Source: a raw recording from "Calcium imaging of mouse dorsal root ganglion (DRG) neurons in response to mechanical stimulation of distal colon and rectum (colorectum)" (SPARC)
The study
Colorectum, spinal nerves and attached DRGs are kept alive ex vivo in warm Krebs solution. The colorectum is distended, sheared by fluid flow and exposed to chemicals to see which sensory neurons respond and in which ganglia they lie.

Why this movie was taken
It is one of many recordings across ganglia, mice and stimuli; nobody chose it for what it shows. L2 DRG, mouse 20191129, male, 8.8 weeks, saline group. The file name indicates mucosal shear (flow along the colorectal lining; 20-30 ml/min in the record). VGLUT2 neurons express GCaMP6f, brighter when calcium rises; only a small share of a ganglion's neurons serve the colon. Widefield. Top: fluorescence as deposited, reduced in size. Bottom: same field, aligned, each spot's rise over baseline relative to its surroundings (black none, white 4%), lightly smoothed; whole-field changes are hidden, and movement, focus shifts or debris can light it up. 175 frames, 0 to 34.8 s, about 0.2 s apart, one kept in 20, so brief events can be missed. Stimulus onset and scale are not recorded.

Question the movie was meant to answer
Does calcium change in any neurons of this ganglion during colorectal shear, and if so, where and when?

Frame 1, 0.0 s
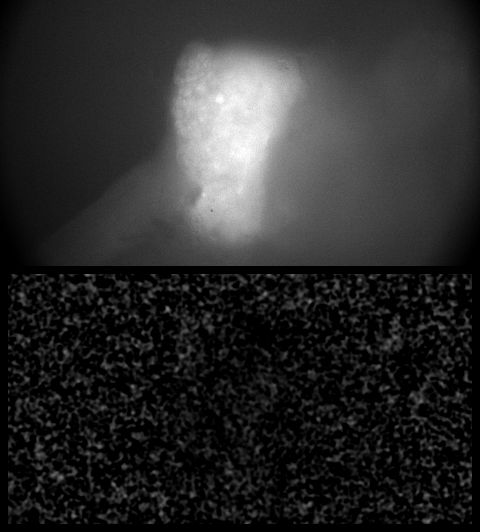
The L2 ganglion is a packed cluster of sensory neuron cell bodies, each sending one branch of its axon to the periphery and another to the spinal cord. A few of these neurons reach the colorectum, at this level mainly through the lumbar splanchnic nerves. When fluid shears the mucosa, mechanosensitive endings may depolarise directly, or epithelial cells may signal to them. If spikes result, they travel along the axon, and those invading the cell body open voltage-gated calcium channels. GCaMP6f then brightens quickly and fades over about a second or longer as calcium is pumped out and buffered. The experiment therefore reads gut sensation at the distant cell body, where a response should be a rounded, soma-sized spot among silent neighbours.

At this moment the ganglion shows no distinguishable activity. Resting GCaMP6f resolves rounded cell bodies along one flank, while overlapping out-of-focus cells blur the rest, and a dim band leaving the narrower end is probably nerve or root. One soma in the upper ganglion is conspicuously bright, but that could reflect strong expression, a shallow position or chronically raised calcium in a stressed cell. The rise map has only fine grain, as strong outside the ganglion as within it, so no neuron is visibly responding yet. Whether flow has begun is unknown.

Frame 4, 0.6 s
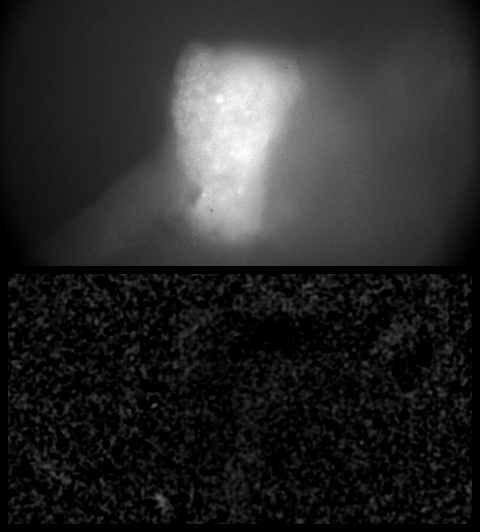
No neuron in the L2 ganglion shows a distinguishable calcium rise over this first 0.6 s. A burst of spikes reaching a cell body should lift GCaMP6f within a few tenths of a second and then fade more slowly, so a strong response would probably have left a rounded, soma-sized spot; none appears among the packed cell bodies. The conspicuously bright soma also gives no rise of its own, so its brightness is steady for now and says nothing about shear.

The faint broad patches on the rise map, along the upper flank and beyond the ganglion, together with a small smudge beside its narrow end, do not match single cell bodies. Cell outlines on the upper flank look slightly different, so a small tissue or focus shift is the likelier cause. Quiet here fits either no flow yet or a ganglion with few colorectal afferents in view; weak or deep firing could still be missed.

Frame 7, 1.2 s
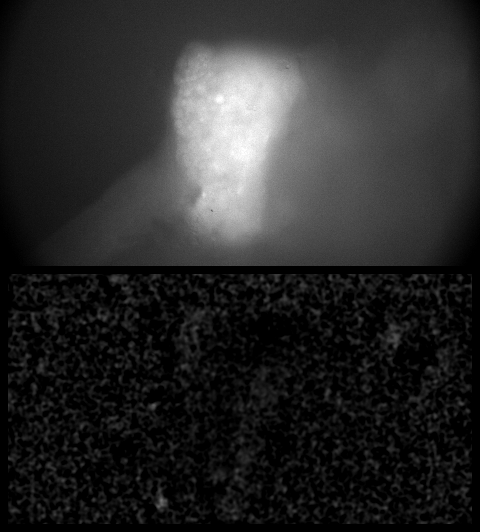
The ganglion's neurons remain quiet through 1.2 s: no cell body shows a distinct calcium rise, and the conspicuously bright soma still adds none. The faint rise along the upper flank persists, but it spans many neighbouring cells, and another weak, diffuse patch runs down the middle of the ganglion. Spiking in one colorectal afferent should lift its own soma sharply and leave its neighbours dark, so these broad patches are more likely a slight offset in the tissue's position or focus. They hold nearly the same strength, and the flank cells stay about as sharp, which fits a standing offset better than firing that starts and stops. Scattered light from deep active cells is possible but less likely, since patches just as strong lie outside the ganglion.

The smudge beside the narrow end has stayed in place for 0.6 s. Persistence alone would fit GCaMP6f's slow decay, but it lies off the packed cell bodies, so it is probably drifting debris or a shifting tissue edge. No shear response can be assigned to a neuron yet.

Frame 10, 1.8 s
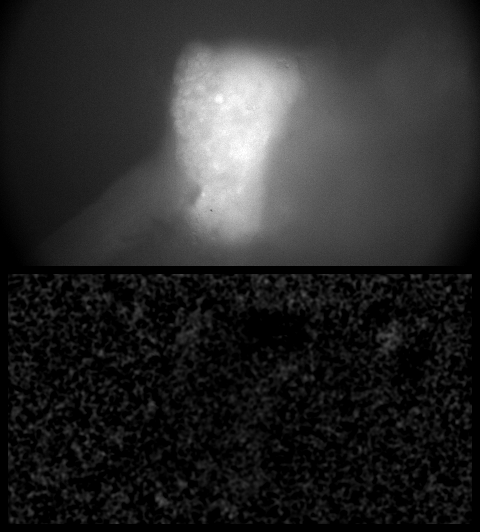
The L2 neurons stay quiet through 1.8 s, with no cell body, including the conspicuously bright one, showing a distinct calcium rise. The diffuse patches down the middle of the ganglion and along the upper flank persist at much the same strength, each across many cells, and a comparable patch outside the ganglion also persists. The whole ganglion has begun to shift slightly since 1.2 s, without a clear change in how sharply the flank cells appear. Tissue motion remains a better explanation than many afferents firing together.

The smudge beside the narrow end is fading. A smaller spot just outside the flank, near the edge of the probable nerve or root, was strongest at about 1.4 s and is now close to the grain. A brief axonal calcium signal could fade this fast, but the spot lies off the cell bodies beside a moving tissue edge, so I would not count it as one. There is still no shear response to assign, and flow may not have started.

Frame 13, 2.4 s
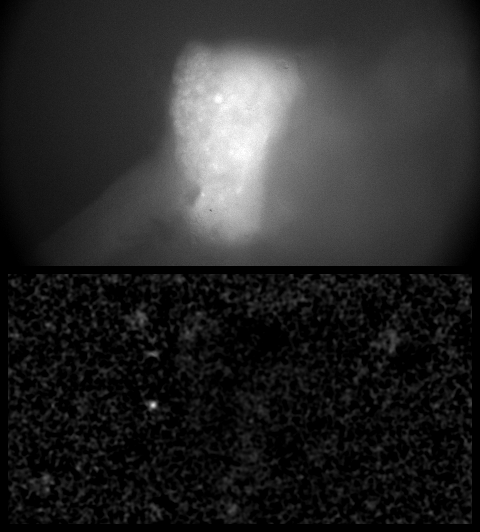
The L2 cell bodies remain without a distinguishable calcium rise through 2.4 s. The sharpest change lies just outside the flank, above the probable nerve or root: a compact spot strengthens from about 2.0 s through 2.4 s without moving, close to where one flickered at 1.4 s. A steady climb over a few tenths of a second would suit GCaMP6f in a spiking neuron, and the spot is close to soma-sized. However, no cell is visible there in the resting fluorescence, and a fainter, flattened streak farther up outside the same flank appears at the same time.

The ganglion itself slides farther in the same direction over this interval. Two off-tissue spots rising together during that movement are more probably loose, weakly fluorescent tissue or debris being displaced with the preparation than shear-driven afferents. A stray neuron or axon is possible; a later decay independent of tissue movement would favour it. The upper-flank patch and those beyond the ganglion remain broad, so they still do not identify a responding neuron.

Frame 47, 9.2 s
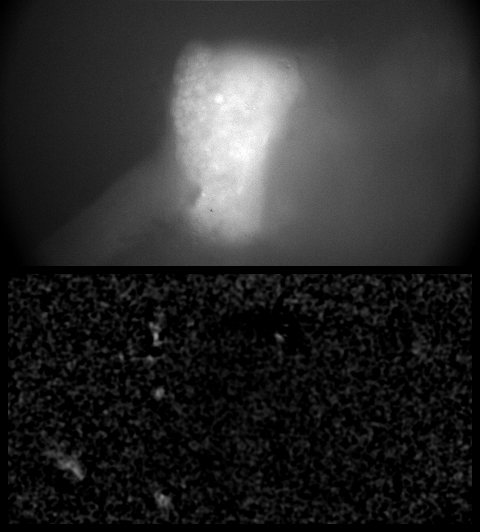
The L2 neurons still show no distinguishable calcium response by 9.2 s, but the whole preparation has been jolted. After a small displacement peaking near 2.8 s, the ganglion lurches about three times as far at 6.2-6.6 s, drifts back over the next two seconds, and by 9.2 s signals outside it announce another lurch. Through this no rounded cell body stands clearly above its neighbours, and the conspicuously bright soma stays steady, so its brightness continues to look like a resting property.

The compact spot outside the flank now looks much less like a neuron. It fades after 3.0 s, reappears higher along the flank at about 5.8-6.2 s, slides back to its earlier place by 7.0 s, is gone before 8 s and returns higher again at 9.2 s. A spiking soma cannot travel many times farther than the ganglion itself, so this is probably a loose strand or debris swept along with each lurch. The signal farther up the flank, the smear near the nerve edge and the spot beside a surface speck on the upper ganglion belong to the same cycle; patches beyond the opposite flank appear in between. Bath flow or a pull through the attached nerve could rock the tissue.

Shear may not have begun, or this ganglion may contain few responsive afferents; weak, deep or brief firing remains possible.

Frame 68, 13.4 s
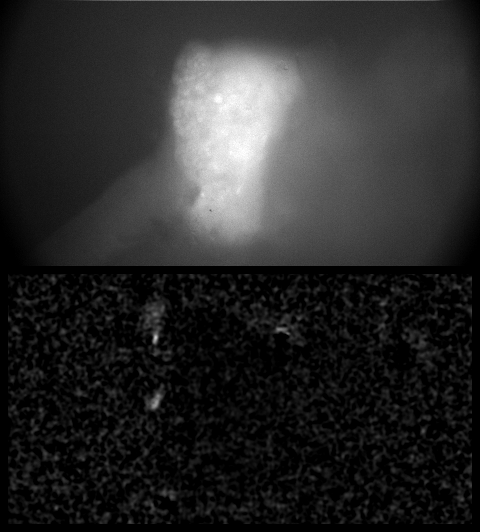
One neuron near the narrow end of the L2 ganglion has probably fired, the first credible candidate in this recording. A roughly soma-sized patch among the packed tissue brightens by a little over one percent within about 0.4 s at 10.8-11.0 s and falls most of the way back by 11.8 s. It brightens again, more weakly, at 12.2-12.6 s in the same place and has nearly cleared by 13.4 s. A fast rise with a decay of about a second is what GCaMP6f gives for one spike or a short burst invading a cell body, and a second event at the same spot is hard to get from drifting debris. The rise is small, perhaps because the soma is deep and overlying fluorescence dilutes it. No other soma rises, and the conspicuously bright cell stays steady.

The rocking does not readily explain it. The lurches come at about 10.2 and 13.2 s, whereas the candidate brightens between them, when the ganglion is almost back in place. By contrast, the spots beside the flank and the curved streak at the surface speck on the upper ganglion follow the lurches, sliding and stretching as they go, and so report movement.

Whether mucosal shear drove the neuron is open. Splanchnic mucosal afferents are usually silent at rest and answer light mucosal contact with a brief burst (PMC6288476), which would fit, but flow timing is unknown and a spontaneous burst would look the same.

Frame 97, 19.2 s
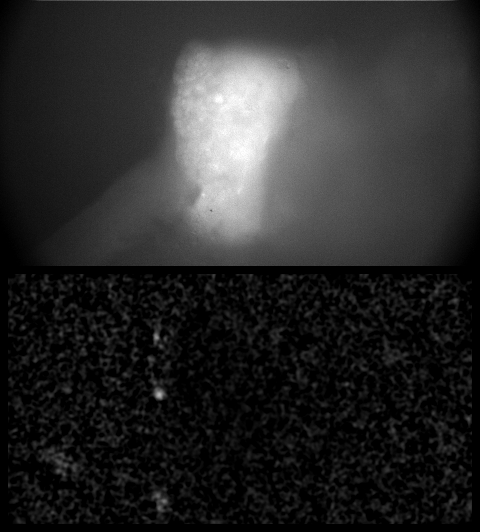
The candidate neuron near the narrow end of the L2 ganglion falls silent again, with no clear transient after its signal clears at about 13.8 s. A faint flicker there near 15 s hardly exceeds the grain. None of the other packed cell bodies gives a soma-sized rise, and the conspicuously bright cell shows neither a transient nor a lasting increase. Two brief events followed by quiet would suit an afferent that fires a few spikes and stops, or one firing irregularly on its own.

The preparation is meanwhile rocked faster. Lurches of the ganglion peak at about 13.2, 15.6 and 18.2 s, and the next is already under way at 19.2 s, so the interval shrinks from about three seconds to about one. The spots beside the flank and the broad patch near the probable nerve follow each lurch. Such a shared cycle outside the cell bodies points to movement rather than separate neurons firing. With no heartbeat or breathing ex vivo, a pump being sped up is the likeliest driver; gut ripples tugging the nerve are an alternative.

The rhythm does not show that mucosal flow has begun, since bath perfusion could also cause it. That the neuron stays silent through these larger lurches argues that tissue motion alone does not produce its signal. Movement may still hide weak firing elsewhere.

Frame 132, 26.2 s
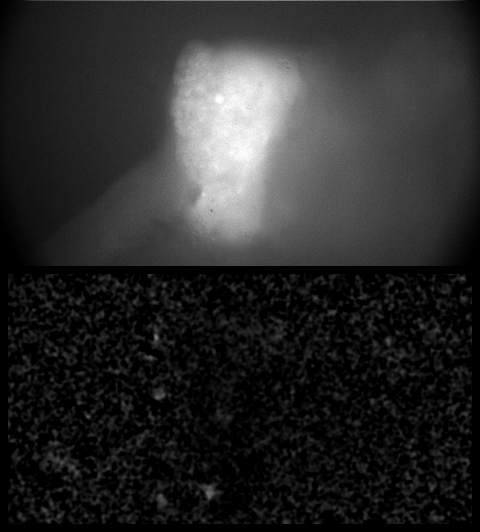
The candidate neuron near the narrow end of the L2 ganglion switches to sustained activity. Its soma-sized rise returns abruptly at 21.0-21.4 s, in the same place as its two brief transients near 11 and 12.4 s. It climbs in uneven steps to about 1.6 percent at 23.8 s and is still above one percent at 26.2 s. Five seconds without returning to baseline is longer than one transient, so calcium entry is probably being renewed by repeated spikes. GCaMP6f resolves single spikes in DRG somata only up to about 4 Hz, and faster trains merge into a raised plateau (PMC6513768).

The ganglion and the spots beside its flank now rock steadily about every 1.2 s. Small ripples on the plateau could be separate bursts or the rocking passing through the cell, but the plateau itself spans every phase of the cycle and persists when the flank spots vanish. Recurrence at one site makes drifting debris unlikely, although a local change of focus cannot be wholly excluded because no cell outline is visible.

The activity begins about three seconds after the rocking quickened. If the rocking comes from faster flow, shear may have recruited this afferent, perhaps with a delay through epithelial mediators; direct tugging on its axon or spontaneous firing are alternatives. No other soma joins in, and the conspicuously bright one stays steady.

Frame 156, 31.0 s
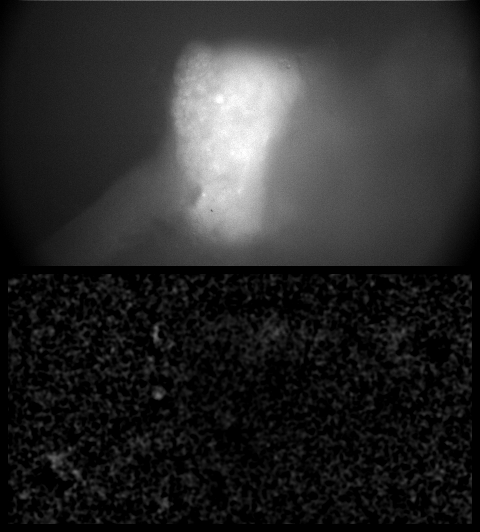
The candidate neuron near the narrow end of the L2 ganglion winds down. Its calcium signal falls to about half a percent by 27.4 s, is briefly renewed to nearly one percent at 27.8-28.0 s, sinks into the grain by about 29 s and stays near baseline through 31.0 s. The renewed rise on the way down looks like one more short burst, followed by GCaMP6f dimming over about a second as calcium is cleared. The whole bout lasted nearly eight seconds.

The regular rocking continues every 1.2 s after the bout has ended, so the mechanical cycle alone does not produce the signal. If shear drove the neuron, the decline could reflect adaptation of its ending or weakening flow; a spontaneous bout would look the same. Repeated transients at one site, followed by a long bout, make a real neuron the better reading, though the rise is small and no cell outline shows.

No other soma rises, and the conspicuously bright cell stays steady. The spots outside the flank and the patch near the nerve still cycle together, recruiting no further visible neuron.

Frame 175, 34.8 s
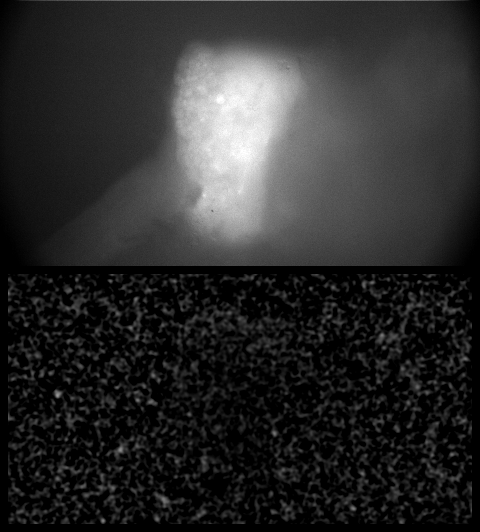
The L2 neurons end the recording quiet: the conspicuously bright soma stays steady, and the candidate near the narrow end does not fire again. The isolated specks at 34.8 s stand barely above that frame's coarser grain, so I would not read them as activity.

The rocking has stopped. The last lurch comes at about 31.4 s, the flank spots are lost from about 32 s, and the ganglion then settles slightly to the side opposite the lurches, the side on which it lay in the first second. The drive that displaced it has probably ended, whether pump, flow or a tug from the gut, but this does not by itself show that shear stopped. The candidate had already fallen silent about two seconds earlier.

The smudge beside the narrow end returns as the tissue settles, is clearest at 32.2-33.2 s and weakens only a little afterwards. It occupies the place it had in the first second and lies off the packed cell bodies, so it reports tissue position rather than calcium in an axon.

Overall, one neuron probably responded: two brief transients near 11 and 12.4 s, then a bout from about 21 to 29 s. With no stimulus timing it cannot be tied to shear, and sparse colorectal innervation or weak firing could explain the silence elsewhere.

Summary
The L2 ganglion holds cell bodies of sensory neurons, a few of which serve the colorectum. Shear at the mucosa can make their endings fire; spikes that invade the cell body let calcium in, and GCaMP6f brightens. Almost all the neurons stayed without a visible rise from 0 to 34.8 s, and the conspicuously bright soma stayed steady. One soma-sized patch near the narrow end was probably active: it gave two brief transients, at 11.0 s (about 1.1 percent) and 12.4 s (0.8 percent), and then a bout that began at 21.0-21.4 s, peaked at about 1.6 percent at 23.8 s and ended near 29 s. All were in the same place.

The preparation was also rocked. The ganglion was displaced at about 2.8, 6.4, 10.2, 13.2, 15.6 and 18.2 s, then every 1.2 s until 31.4 s, after which it settled near its starting position. Bright spots outside the flank travelled with each lurch much farther than the ganglion itself moved, so they are probably loose tissue or debris, not calcium.

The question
The movie answers this partly. One neuron near the narrow end probably shows calcium changes, at 11.0-11.8 s, 12.2-13 s and 21.2-29 s; no other cell does so visibly. The fast rises, decay of about a second, recurrence at one site and persistence through the rocking favour a neuron over debris. The rises are small, about one to two percent where overlying fluorescence dilutes them, no cell outline shows, and the spot lies near a dark speck, so local refocusing cannot be wholly excluded. They would probably miss the 3 percent rise within 200 ms used for such recordings in PMC6513768. Flow onset is unknown, so a spontaneous origin remains possible. Signals beside the flank and nerve are movement. Weak, deep or brief firing could have been missed.

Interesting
1. The rocking quickens about threefold and stops near 31 s. A pump being sped up and switched off could do this and might mark the shear period: a distension recording of this ganglion shows no such regular rocking, and a second shear recording shows only weaker, irregular lurches that end at about 17 s. Gut contractions tugging the nerve are less likely if the bath contained nifedipine, as in a similar preparation (PMC6513768). I am confident of the rhythm, unsure of its cause. Compare it with pump logs, and film the colon.

2. The candidate neuron fires briefly while the rocking is slow, and for nearly eight seconds starting about three seconds after it quickens, ending before the rocking does. It could be a mucosal afferent recruited as flow strengthens, perhaps aided by epithelial serotonin, then adapting; mucosal afferents typically answer light contact with a brief burst (PMC6288476), so the long bout needs explaining. The same spot stays quiet in this layer's distension recording, which fits a mucosal afferent but also chance firing. Tugging on its axon is another possibility. Confidence is moderate that a neuron fired, low that shear caused it. Repeat timed flow steps, analyse every frame, back-label colonic neurons, and test nerve block or a 5-HT3 antagonist.

3. The bright soma neither rises nor fades. It may simply express more GCaMP6f, or hold chronically high calcium after injury; its steadiness cannot separate these. Confidence in steadiness is good. Test with high potassium, then ionomycin and calcium chelation, plus a viability dye. High potassium would also show whether the silent neighbours can respond.

